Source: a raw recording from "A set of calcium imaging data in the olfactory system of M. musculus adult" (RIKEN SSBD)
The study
The authors use two-photon GCaMP imaging in living adult mice to record olfactory sensory neurons (OSNs) and mitral/tufted cell dendrites under controlled nasal airflow and odor presentation. Across the collection they vary airflow rate, odor, dilution, and periodic versus continuous airflow.

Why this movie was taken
It is one trial (field anterior3, trial 2, airflow rate 100, probably mL/min) of a series comparing airflow rates; the same field was also filmed at 50 and 200. It shows OSN axon terminals in olfactory bulb glomeruli. GCaMP (variant not recorded) brightens when calcium rises. Both panels show the same 509 x 509 µm field, 1.99 µm per pixel. Left: fluorescence, fixed contrast. Right: dF/F against the mean of 0-9 s: black no change, red +12%, yellow +32%, white +60% or more, blue -10%, cyan -20%. There are 104 frames, 0.429 s apart, from 0.0 to 44.2 s. Stimulus times are not recorded; airflow onset is inferred, from sampled trials of the series, at about 13 s; its end is not given. Frames are 3-frame running means, without motion or bleaching correction. The scan cannot resolve sniffs; fast flicker or banding may be aliasing.

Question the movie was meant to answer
Does nasal airflow at this rate change calcium in OSN axon terminals, and if so where and when?

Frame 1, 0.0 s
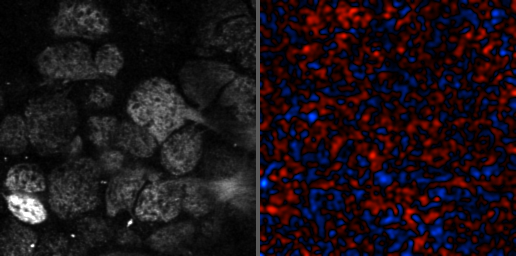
Olfactory sensory neurons (OSNs) in the nose send their axons to the olfactory bulb, where those expressing the same odorant receptor generally converge on shared glomeruli. Here about twenty GCaMP-filled glomeruli lie side by side as rounded, finely mottled patches of axon terminals. The unlabelled gaps between them probably hold juxtaglomerular cells and blood vessels. One large glomerulus narrows into a tapering stalk, and a diffuse streak runs into a lower one; both are probably axon bundles arriving from the nerve layer.

Spikes reaching these terminals open voltage-gated calcium channels, and the calcium entry drives glutamate release onto mitral, tufted and periglomerular cells. GCaMP therefore reports the bulb's sensory input. Other work shows that many OSNs respond to air pressure as well as odor, through the same cAMP cascade, so airflow alone may excite some glomeruli. This trial tests that at one flow rate.

For now the terminals are at baseline, well before the inferred onset: the dF/F fluctuations are small, of both signs, and do not follow glomerular outlines, as expected from noise. One glomerulus is far brighter than its neighbours, but resting brightness mixes GCaMP expression, axon density, depth and resting calcium, so it does not show that its axons are more active.

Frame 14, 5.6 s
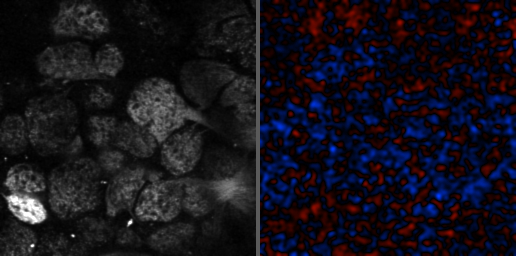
The OSN terminals stay at rest: no glomerulus makes a sustained calcium rise, and their resting brightness and mottled texture hold. In other work, OSNs fire spontaneously at low rates, largely from constitutive odorant-receptor activity. Across the thousands of axons in one glomerulus such spikes would be mostly unsynchronised, so their small calcium entries probably average into a steady signal.

The weak fluctuations are not entirely patternless, which refines the earlier reading of plain noise. The uppermost glomerulus and its surroundings swing slightly above and below baseline several times, and by 5.6 s a broad middle band, glomeruli and gaps alike, lies slightly below it. Because these bands cross glomerular borders, breathing-related tissue movement or aliased sniff-locked input is more likely than a receptor-specific response. A small patch among the lower glomeruli brightens around 2.6 s and then fades, too weak and brief to call activation. A real airflow response should exceed these swings and fill whole glomeruli.

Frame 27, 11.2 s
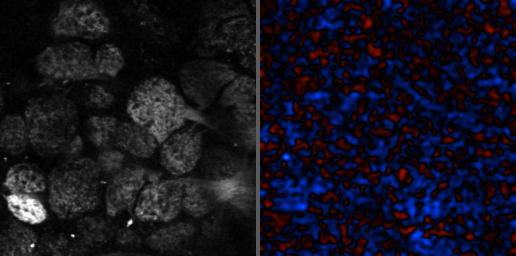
The OSN terminals remain at rest, with no glomerulus making a sustained calcium rise before the inferred airflow onset. The middle band that was slightly below baseline at 5.6 s is slightly above it at 7.3 s, then breaks up. The uppermost glomerulus and its surroundings rise weakly again near 8.6 s and fall back within two seconds. These reversals still cross glomeruli and gaps alike, which favours tissue movement or aliased breathing over firing by axons of one receptor type.

One oval glomerulus near the bottom follows its own outline somewhat better. It dips around 6.4–7.3 s, then flickers in both directions. Slightly varying spontaneous or sniff-driven input could do this, but the change is too small to separate from noise.

By 11.2 s the field leans faintly below baseline, especially among the lower glomeruli. Slight bleaching or focus drift could explain that without any fall in terminal calcium, and the lean may not last.

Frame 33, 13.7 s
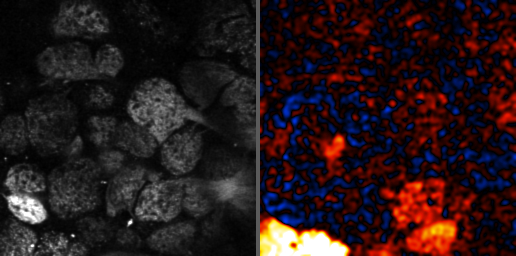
The axon terminals of a few glomeruli now take up calcium, at about the inferred airflow onset. At 12.9 s nothing stands out. By 13.3 s two neighbouring glomeruli in the lower corner have risen sharply, and by 13.7 s they exceed +60% in most places and are visibly brighter in raw fluorescence. The lower oval glomerulus (about +15–25%), the mottled one above it and a small wedge of terminals beside a large glomerulus follow more weakly. Frame averaging blurs the exact order.

These rises fill glomeruli and stop at their borders, unlike the earlier bands. The brightest resting glomerulus, right beside the strongest responders, does not rise. Tissue movement would not select glomeruli this way; synchronous firing by OSNs of particular receptor types would. Airflow probably drives their cilia through the cAMP cascade, though trace odor in the air could do the same.

The faint field-wide lean below baseline was gone by 12.4 s, so bleaching did not cause it.

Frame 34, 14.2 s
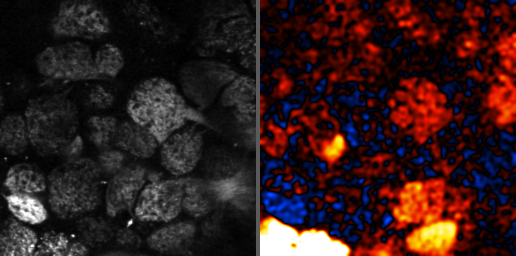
Airflow-linked input now reaches more glomeruli, while those already active gain calcium. The large stalked glomerulus, barely above noise at 13.7 s, rises to about +10–15% across its rounded body, and glomeruli at the field edge beside it rise slightly more. The lower oval, the mottled one above it and the small wedge all strengthen; the corner pair is now almost entirely above the +60% display limit.

Each responding glomerulus pools axons of one receptor type, so graded amplitudes probably reflect how strongly each type is driven. The later appearance of weak responders need not mean later firing: slow summation of spike-evoked calcium, GCaMP kinetics and frame averaging would all delay their emergence from noise.

The response remains selective: the glomerulus just below the stalked one stays near baseline. The brightest resting glomerulus now dips a few percent across much of its area. Presynaptic inhibition or reduced spontaneous firing could cause this, but so could a slight focus shift.

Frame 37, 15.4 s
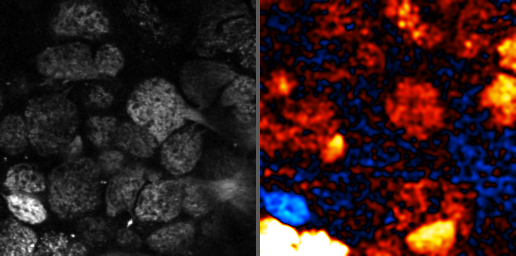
The OSN inputs now diverge in time course, so airflow does not simply switch every responding glomerulus on together. The corner pair exceeds the dF/F limit, but its raw fluorescence peaks at 14.6 s, and by 15.4 s the outer member has lost about a sixth of its rise and the inner one almost a third. The mottled lower glomerulus also peaks by 14.6 s and falls to patchy, weak elevation, and the wedge and lower oval slip more modestly. Meanwhile the main edge glomerulus climbs to about +30%, and terminals near the top peak only around 15.0 s. Indicator lag alone would not easily produce these opposite trends, so receptor types probably differ in recruitment or adaptation; calcium feedback on the cAMP cascade or presynaptic inhibition could explain early decay.

The drive is also broader than a few strong responders. The large dim glomerulus beside the wedge, its neighbour toward the field edge and a small patch near them gain about +7 to +16%.

The brightest resting glomerulus deepens to roughly −15% within its own outline, which makes suppressed spontaneous firing or presynaptic inhibition more plausible than at 14.2 s. The shallower dip across the diffuse axon streak crosses borders, so focus or blood-flow changes remain possible there.

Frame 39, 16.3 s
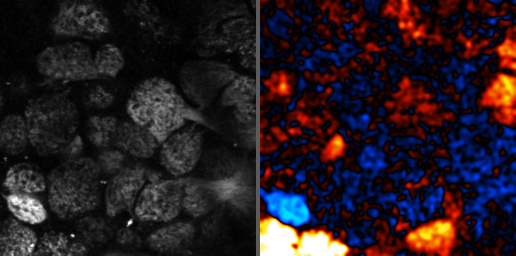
The OSN input is now waning in most responding glomeruli, though unevenly. Calcium in the large stalked glomerulus fades to a patchy remnant, the mottled lower glomerulus is slightly below baseline, and the wedge, the top group and the large dim glomerulus beside the wedge weaken. The corner pair keeps relaxing from its 14.6 s peak: in raw fluorescence the outer member retains about 70% of its rise at 16.3 s and the inner one about half. The edge glomeruli hold relatively more of their own gain.

Calcium pumps and exchangers are probably clearing calcium faster than fewer spikes, or less entry per spike, can replace it. Because glomeruli that rose together decay by different fractions, OSN adaptation or presynaptic inhibition during continuing airflow fits better than a common end of the stimulus, though that is not excluded. Gaps between glomeruli also drift slightly downward, so a focus shift may exaggerate the weaker losses.

The brightest resting glomerulus deepens to about −15 to −20%, and a small round central one now dips a few percent within its own outline. Reduced spontaneous input may therefore affect more than one receptor type, though the second dip is close to background.

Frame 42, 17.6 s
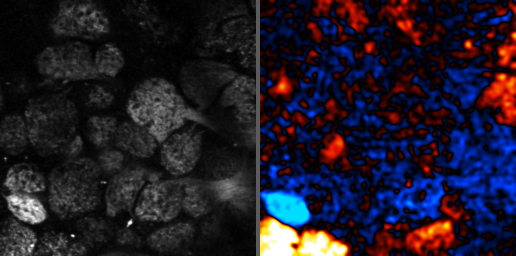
The OSN terminals split further into transient and sustained inputs. Calcium in the large stalked glomerulus falls into background by 17.2 s, and the lower oval, edge glomeruli and wedge decline without reaching baseline. In raw fluorescence the corner pair stops its steep fall by about 17 s and levels off, the outer member near half of its peak rise and the inner near 40%. Its axons therefore probably fire a strong onset burst and then continue at a lower rate, as expected of partial adaptation or steady presynaptic inhibition.

The mottled lower glomerulus goes the other way: it does not stop at rest but falls to about −6%, below its surroundings, so its firing or its calcium entry per spike may have dropped under the resting level.

The brightest resting glomerulus reaches about −20% or slightly below, sharply confined to its outline. A fall this large suggests that part of its resting brightness was calcium-dependent, probably from high spontaneous input that is now reduced in the nose or at the terminals. Inhibition recruited by the active corner pair is possible but untested here.

The central dip noted at 16.3 s has faded. Around the axon streak, the weak dip spreads across glomeruli and gaps, more like focus or blood-flow change.

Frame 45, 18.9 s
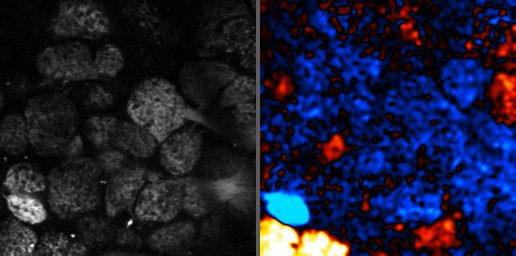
The sensory input settles into a narrower, steadier state. Calcium in the lower oval and edge glomeruli falls further, mostly to about +10%, while the small wedge of terminals holds nearly steady. The corner pair's raw fluorescence stays on its plateau, about five seconds after its rise. Its axons probably still fire, since GCaMP decay alone would have kept lowering the signal, and airflow has probably not stopped.

The brightest resting glomerulus is now uniformly at the −20% display limit, but raw fluorescence shows it still sinking, to about −25%. Its sustained, sharply bounded loss favours reduced spontaneous input or presynaptic inhibition. The mottled lower glomerulus also holds about −7%, against about −2% around it.

Most other terminals, including the stalked glomerulus, drift a few percent below baseline together with the gaps. This breadth fits a slow focus shift, bleaching or blood-vessel dilation better than suppression of many receptor types, and it may exaggerate the weaker declines. The dim glomerulus between the stalked and edge glomeruli dips along its own border by 18.9 s, so real suppression there is possible but barely exceeds the background drift.

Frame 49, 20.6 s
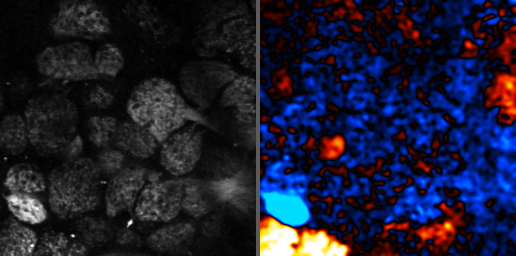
The OSN input stops narrowing, and in one place it recovers. Calcium in the small wedge of terminals climbs by about a third from its low point at 19.7 s, to an average of +12% with patches near +18%, while the tissue around it stays at or below baseline. The edge glomeruli also strengthen slightly. Ongoing decay or a broad focus shift would not produce such a local rise, so these axons are probably being driven harder again. Sniffing combined with continuing airflow, partial recovery from adaptation or easing presynaptic inhibition could do this. The lower oval holds a patchy elevation, and the corner pair stays on its plateau.

The brightest resting glomerulus stays beyond the −20% display limit, at about −25 to −28% in raw fluorescence. From about 19.7 s, its neighbour on the side away from the corner pair dips weakly, roughly −5 to −10%. Reduced input may now involve that glomerulus too, but the dip is patchy and could partly be background drift.

The dip in the dim glomerulus beside the stalked one neither grows nor fades, staying near −6%, only about two percent below its surroundings.

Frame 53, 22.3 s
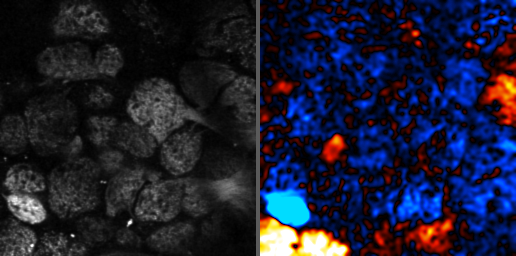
Sensory input to the responding glomeruli is steady or slightly rising. The main edge glomerulus strengthens from about +10 to +15%, while the adjacent lower edge terminals, the wedge and the lower oval hold their gains. With the corner pair still on its plateau, continued airflow remains likely, and the slow gains suggest partial recovery from adaptation or inhibition under constant drive.

The mottled lower glomerulus keeps its undershoot rather than recovering: it averages about −8%, against −1 to −2% around it, and largely fills its own outline. Its axons may fire below their resting rate because of adaptation, or presynaptic inhibition may be reducing calcium entry per spike. Thin positive and negative lines along nearby borders show a slight tissue shift, but this is under half a micrometre, far too little to darken a whole glomerulus.

The brightest resting glomerulus stays near −28% in raw fluorescence. The weak dip in the dim glomerulus beside the stalked one is unchanged near −6%, and background drift is still possible there.

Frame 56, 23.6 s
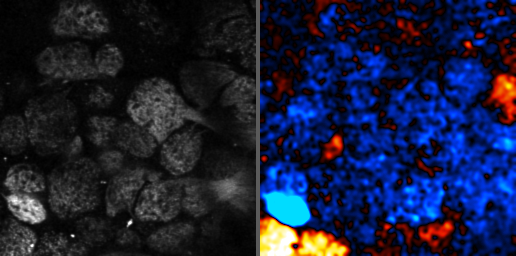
The OSN terminals begin to lose their airflow-driven input together, about ten seconds after its inferred onset. Until 23.2 s the outer corner glomerulus and the lower oval hold. By 23.6 s the inner corner glomerulus has fallen to about +30–50%, the outer one turns down in raw fluorescence, and the oval and wedge drop by about a third or more, with the edge glomeruli starting to slip. Glomeruli with very different amplitudes turning within about half a second suggest that the drive itself is weakening or ending, rather than each receptor type adapting separately. The inner corner glomerulus starts slightly earlier and falls faster, so its terminals may clear calcium more quickly or stop firing sooner.

The brightest resting glomerulus is at its lowest, roughly −30% in raw fluorescence, and its neighbour's dip becomes more even and closer to that neighbour's outline. The mottled glomerulus stays near −9%, clearly below its surroundings, which keeps tissue shift a weak explanation. Gaps and unresponsive glomeruli also drift a few percent below baseline, probably from focus, bleaching or blood-flow change, but this is too slow and too small to explain the shared turn.

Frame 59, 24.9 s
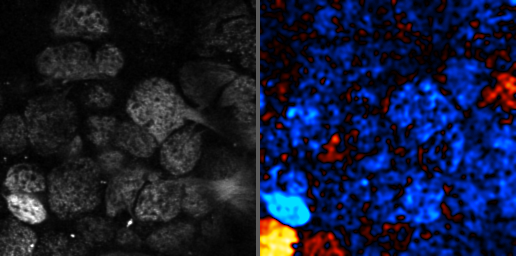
The responding OSN terminals now lose calcium together, which suggests that the airflow drive has ended or sharply weakened. Between 23.6 and 24.9 s, the inner corner glomerulus falls to about +5–10%, its partner drops below the display limit to roughly +30–45%, and the lower oval falls to baseline or just below. The wedge and edge glomeruli lose about half of their remaining gain. With fewer spikes arriving, pumps and exchangers probably clear the calcium, while GCaMP kinetics and frame averaging stretch the decay. The inner glomerulus empties much faster than the outer, so calcium clearance or residual firing differs between the two sets of terminals.

The brightest resting glomerulus begins to lift off the −20% limit by 24.5–24.9 s, and its raw fluorescence has been rising since 23.6 s. This opposite change, with the same timing, argues against a field-wide focus shift and suggests its suppression depended on airflow. The stalked and mottled glomeruli stay below baseline, the mottled one most clearly relative to its surroundings, perhaps from lingering adaptation or inhibition.

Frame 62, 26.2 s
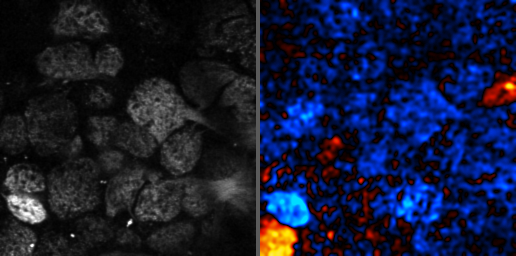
The OSN input keeps withdrawing, though not everywhere. The inner corner glomerulus loses its last even calcium elevation by about 25.7 s and now only flickers near baseline, as the lower oval does. Its partner declines more slowly, to roughly +25–30%, and the wedge weakens to about +5%. Reduced spike input with continuing calcium clearance fits this, although the much slower outer glomerulus suggests some residual firing or slower clearance there.

The edge glomeruli separate. The lower part falls back to baseline, while the main one, which had halved by 24.9 s, stops falling and holds about +8%, with a hot spot above +30%. Residual or sniff-driven firing could sustain these terminals.

The brightest resting glomerulus rises to about −15%, while its neighbour's dip largely disappears. Both changes fit easing suppression, at different rates. The mottled glomerulus does not change with them: it stays near −8%, so its undershoot, perhaps adaptation or lingering inhibition, outlasts the strong responses.

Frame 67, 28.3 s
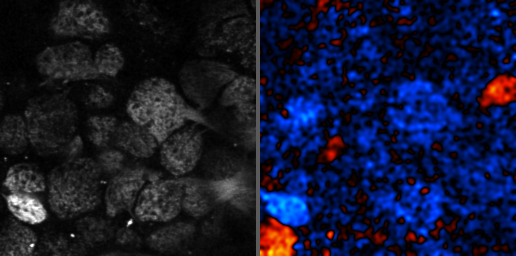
The strongest airflow-driven input keeps decaying, while a few terminals hold a weaker elevation. The outer corner glomerulus falls gradually from about +25% to about +15%, and its inner partner stays near baseline. Four seconds after the shared drop, GCaMP decay alone is unlikely to explain this slow tail, because the equally bright inner partner emptied in about two seconds; slow calcium clearance or residual firing probably contributes. The edge terminals lose their hottest spot but become more evenly elevated, rising from about +8% to +11–13% on average, and the wedge holds near +5%. A rise after the drop cannot be passive decay and suggests renewed or continuing low-rate firing, perhaps sniff-driven.

The brightest resting glomerulus eases to about −11 to −14%, consistent with slow relief of suppression. The mottled glomerulus also recovers a little, from about −8 to −5.5%, as its inhibition or adaptation probably eases; the field's shift of under half a micrometre is too small to explain a change across the whole glomerulus. A dip of about −10% persists in the upper part of the large dim glomerulus beside the wedge, but its incomplete outline leaves local suppression uncertain.

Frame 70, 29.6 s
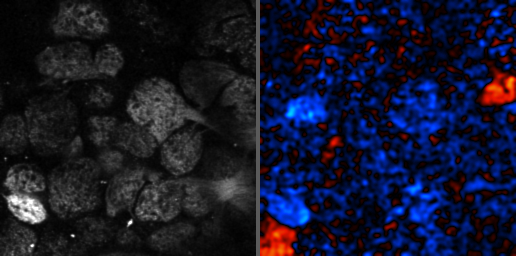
The OSN terminals continue a slow return toward rest, with excitation and suppression easing together. Calcium in the outer corner glomerulus slips to mostly +10–20%, and the wedge shrinks to patches near +10%, which fits weak residual firing plus slow clearance. The edge terminals instead hold about +15–20%, and the elevation spreads slightly along the field edge by 29.6 s. Their separate time course still suggests ongoing sniff-driven or spontaneous input.

The brightest resting glomerulus recovers to about −10%, as expected if its resting input is gradually returning. The weak background deficit also breaks up, so focus or blood-flow recovery may contribute a little. The stalked glomerulus follows with a fainter, patchier dip.

The dip in the upper part of the large dim glomerulus beside the wedge does not ease but becomes more compact, about −10 to −15%. That makes a local loss of input more plausible, although it still covers only part of the glomerulus. In the mottled glomerulus the dip remains patchy, while opposite-signed marks reappear near the axon streak, so slight movement cannot be excluded.

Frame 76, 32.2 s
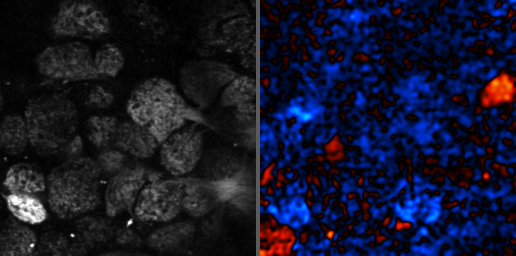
The OSN terminals keep drifting toward rest, with one clear input persisting. Calcium in the outer corner glomerulus continues its slow decay, averaging about +7% by 32.2 s and breaking into patches. The wedge brightens slightly around 31.3 s, with patches just above +10%, but a weak positive band crosses glomeruli and gaps at 30.5–31.3 s, and the wedge falls back once the band passes. That peak is therefore poor evidence of renewed firing. The edge terminals instead hold an even +14%, with patches near +18%, within one outline before, during and after the band. They probably still receive spontaneous or sniff-driven spikes rather than simply clearing old calcium.

Suppression eases unevenly. The brightest resting glomerulus becomes patchier, slightly above −10%, as expected if its resting input is returning. The mottled glomerulus is unchanged within its fluctuations, about −5 to −6% and still a few percent below its surroundings, so lingering adaptation or inhibition may persist. The dip in the large dim glomerulus beside the wedge shrinks at its margins as the band passes, but its core stays near −10%, so partial loss of input there remains possible.

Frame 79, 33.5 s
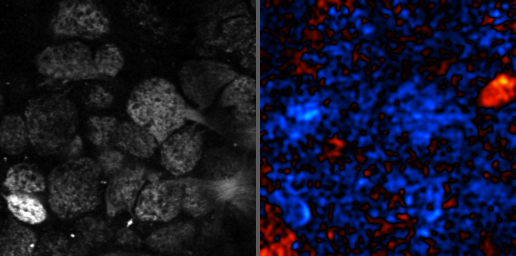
The edge terminals still receive drive while most other terminals stay close to rest. Their calcium holds steady at about +13%, with patches near +17%, within the same outline, so spontaneous or sniff-driven spikes probably sustain it. The outer corner glomerulus falls to about +5% with scattered patches near +10%, and the wedge breaks up, suggesting that their residual input is weak.

The brightest resting glomerulus recovers in its interior but keeps a crescent of about −10 to −15% on one side. A field shift of about half a micrometre is enough to leave such a rim at this very bright border, so the crescent is probably movement while the interior shows resting input returning. The mottled glomerulus averages about −4 to −5%, only a little below its surroundings, so its undershoot is probably also easing; the stronger loss along its lower inner border may be movement.

The dip in the large dim glomerulus beside the wedge persists near −10% and broadens slightly. A faint deficit also spreads over the stalked glomerulus and part of its stalk, through lower axonal calcium or a focus shift.

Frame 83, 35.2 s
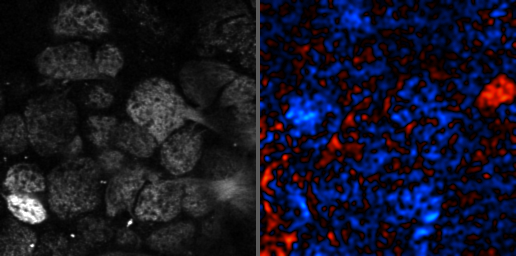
The OSN terminals stay close to rest, and the last clear excitation now weakens slightly. The edge terminals lose their stronger spot by 34.3–34.8 s and settle from about +13 to +10%, as expected if their residual firing drops a little. The outer corner glomerulus breaks into weaker patches, so its slow return to resting calcium is probably nearly complete.

Tissue movement explains much of the rest. Thin positive lines appear along one side of the stalked glomerulus and at the outer border of the mottled bright glomerulus above the brightest one. The wedge's patch spreads beyond its outline into a diagonal band, so it no longer shows input to that wedge alone. The stalked glomerulus's deficit breaks up at the same time, favouring a position or focus shift over a lasting calcium loss.

The brightest resting glomerulus's crescent fades, bringing it closer to baseline. The large dim glomerulus still holds its partial dip, near −10%, so reduced local input remains possible there. The mottled lower glomerulus stays about −6% overall, a few percent below its surroundings; the sub-micrometre shift can sharpen the loss at its lower inner border but not lower the whole glomerulus, so some real suppression probably remains.

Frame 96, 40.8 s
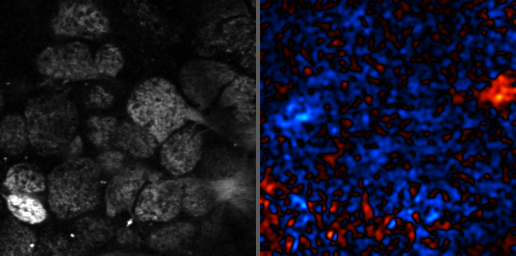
The OSN terminals stay near rest, with one input still clearly raised. Calcium in the edge terminals holds at about +10–13%, with spots above +20% by 39.9–40.8 s, roughly 16 seconds after the shared drop. That is too long for GCaMP decay, and the field has shifted by less than a micrometre, too little to brighten a whole glomerulus evenly. Spontaneous or sniff-driven spikes probably sustain it, though a slow focus change is not excluded. The outer corner glomerulus thins to scattered patches and the wedge sinks into background, so the airflow response there is essentially over.

The large dim glomerulus beside the wedge keeps its dip: the margins spread and contract, but the upper core stays near −10% throughout, even while a weak positive band crosses the middle of the field at 39.1 s. Local input loss remains plausible, although a fixed focus or blood-volume change over part of the glomerulus would look the same. The stalked glomerulus matches its outline at 37.8 s but loses its dip during that band, so focus or tissue movement is likelier there. The brightest resting glomerulus is near baseline apart from its border, consistent with largely restored resting input.

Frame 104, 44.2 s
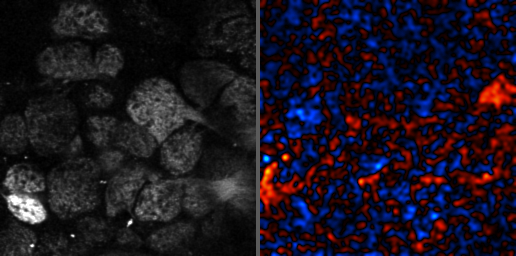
The OSN terminals end the recording near rest, with no second airflow response. Calcium in the edge terminals dips to about +6% at 42.1–42.5 s, then climbs back within the same outline to about +10%, with patches near +15%. A fall and recovery inside one glomerulus fits fluctuating sniff-driven or spontaneous firing better than leftover calcium or a fixed position shift. The corner pair stays within background.

The new rise along the outer border of the mottled bright glomerulus is probably tissue movement. It appears at 43.8 s with paired gains and losses at nearby bright points and other borders, and does not fill the glomerulus. Over the same last second the large dim glomerulus's upper core eases from about −10 to −6% while the whole field lifts by about one percent, so local input loss there remains unproven.

Overall, this trial supports selective airflow-linked input: several glomeruli gain calcium briefly or for about ten seconds, while the brightest resting one reversibly loses it and the mottled one undershoots after its early rise.

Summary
OSNs expressing the same receptor generally converge on shared glomeruli, so GCaMP in their terminals reports each receptor channel's input to the bulb. Until 12.9 s, about twenty glomeruli show only weak swings that cross their borders. At 13.3–13.7 s, near the inferred airflow onset, calcium rises sharply in a corner pair and more weakly in several other glomeruli. Synchronous spiking probably opens terminal calcium channels. The corner pair peaks at 14.6 s, relaxes to roughly 40–50% of its peak by about 17 s, and holds that plateau until 23 s, when most remaining responders fall together within one to two seconds. The stalked, top and large dim glomeruli respond only at onset; the mottled one does too, then stays 6–9% below baseline for about ten seconds. The brightest resting glomerulus does the opposite: it falls from 14.2 s to about −30% in raw fluorescence at 23.6 s, then recovers over about ten seconds, consistent with reversible loss of resting input or presynaptic inhibition. By 44.2 s the corner pair is at background, but the edge terminals remain near +10%.

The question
Very probably yes. The 15.4 s frame shows gains filling the corner pair, lower oval, wedge, edge, stalked and large dim glomeruli, beside a bordered loss in the brightest one. By 22.3 s mainly the corner pair, edge terminals, wedge and lower oval remain raised, and comparison of 0.0 with 44.2 s shows that the main changes reverse. Single trials of the same field at 50 and 200 show the same glomeruli changing at the same time. The onset peak is almost the same at 50 and 100, but the plateau grows with rate: about 30%, 50% and 80% of the peak in the outer corner glomerulus. The loss in the brightest one also grows, to about −22%, −31% and −35%. Earlier work likewise found airflow-driven OSN input in about half of glomeruli, with receptor-specific strength (reviewed in PMC13116878). Stimulus times are not recorded and no zero-flow trial was examined, so trace odor or altered breathing could still contribute, especially to the rate-insensitive onset peak.

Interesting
1. The brightest resting glomerulus loses calcium while its neighbours gain it, in all three trials. Its axons may fire tonically and be silenced in the nose, or be inhibited presynaptically. I am confident in the loss, not its mechanism. Blocking GABA-B and D2 receptors in the bulb, and recording OSN activity in the nose, would separate these.

2. Input has an onset burst and a sustained part, and the balance depends on receptor type and rate. The stalked and mottled glomeruli are transient at 50 and 100 but stay raised at 200; the mottled one undershoots most at 50. Adaptation or presynaptic inhibition that stronger drive overcomes could explain this. Repeated trials with and without the same blockers, and with filtered air, would test it.

3. The edge terminals stay raised about 20 seconds after the shared drop, and do so in all three trials. Here the signal even rises after the drop, and the field shifts by less than a micrometre, so leftover calcium and movement are unlikely. Continued sniff-driven or spontaneous firing is my best guess, with moderate confidence. Recording breathing and briefly closing the naris would test this.

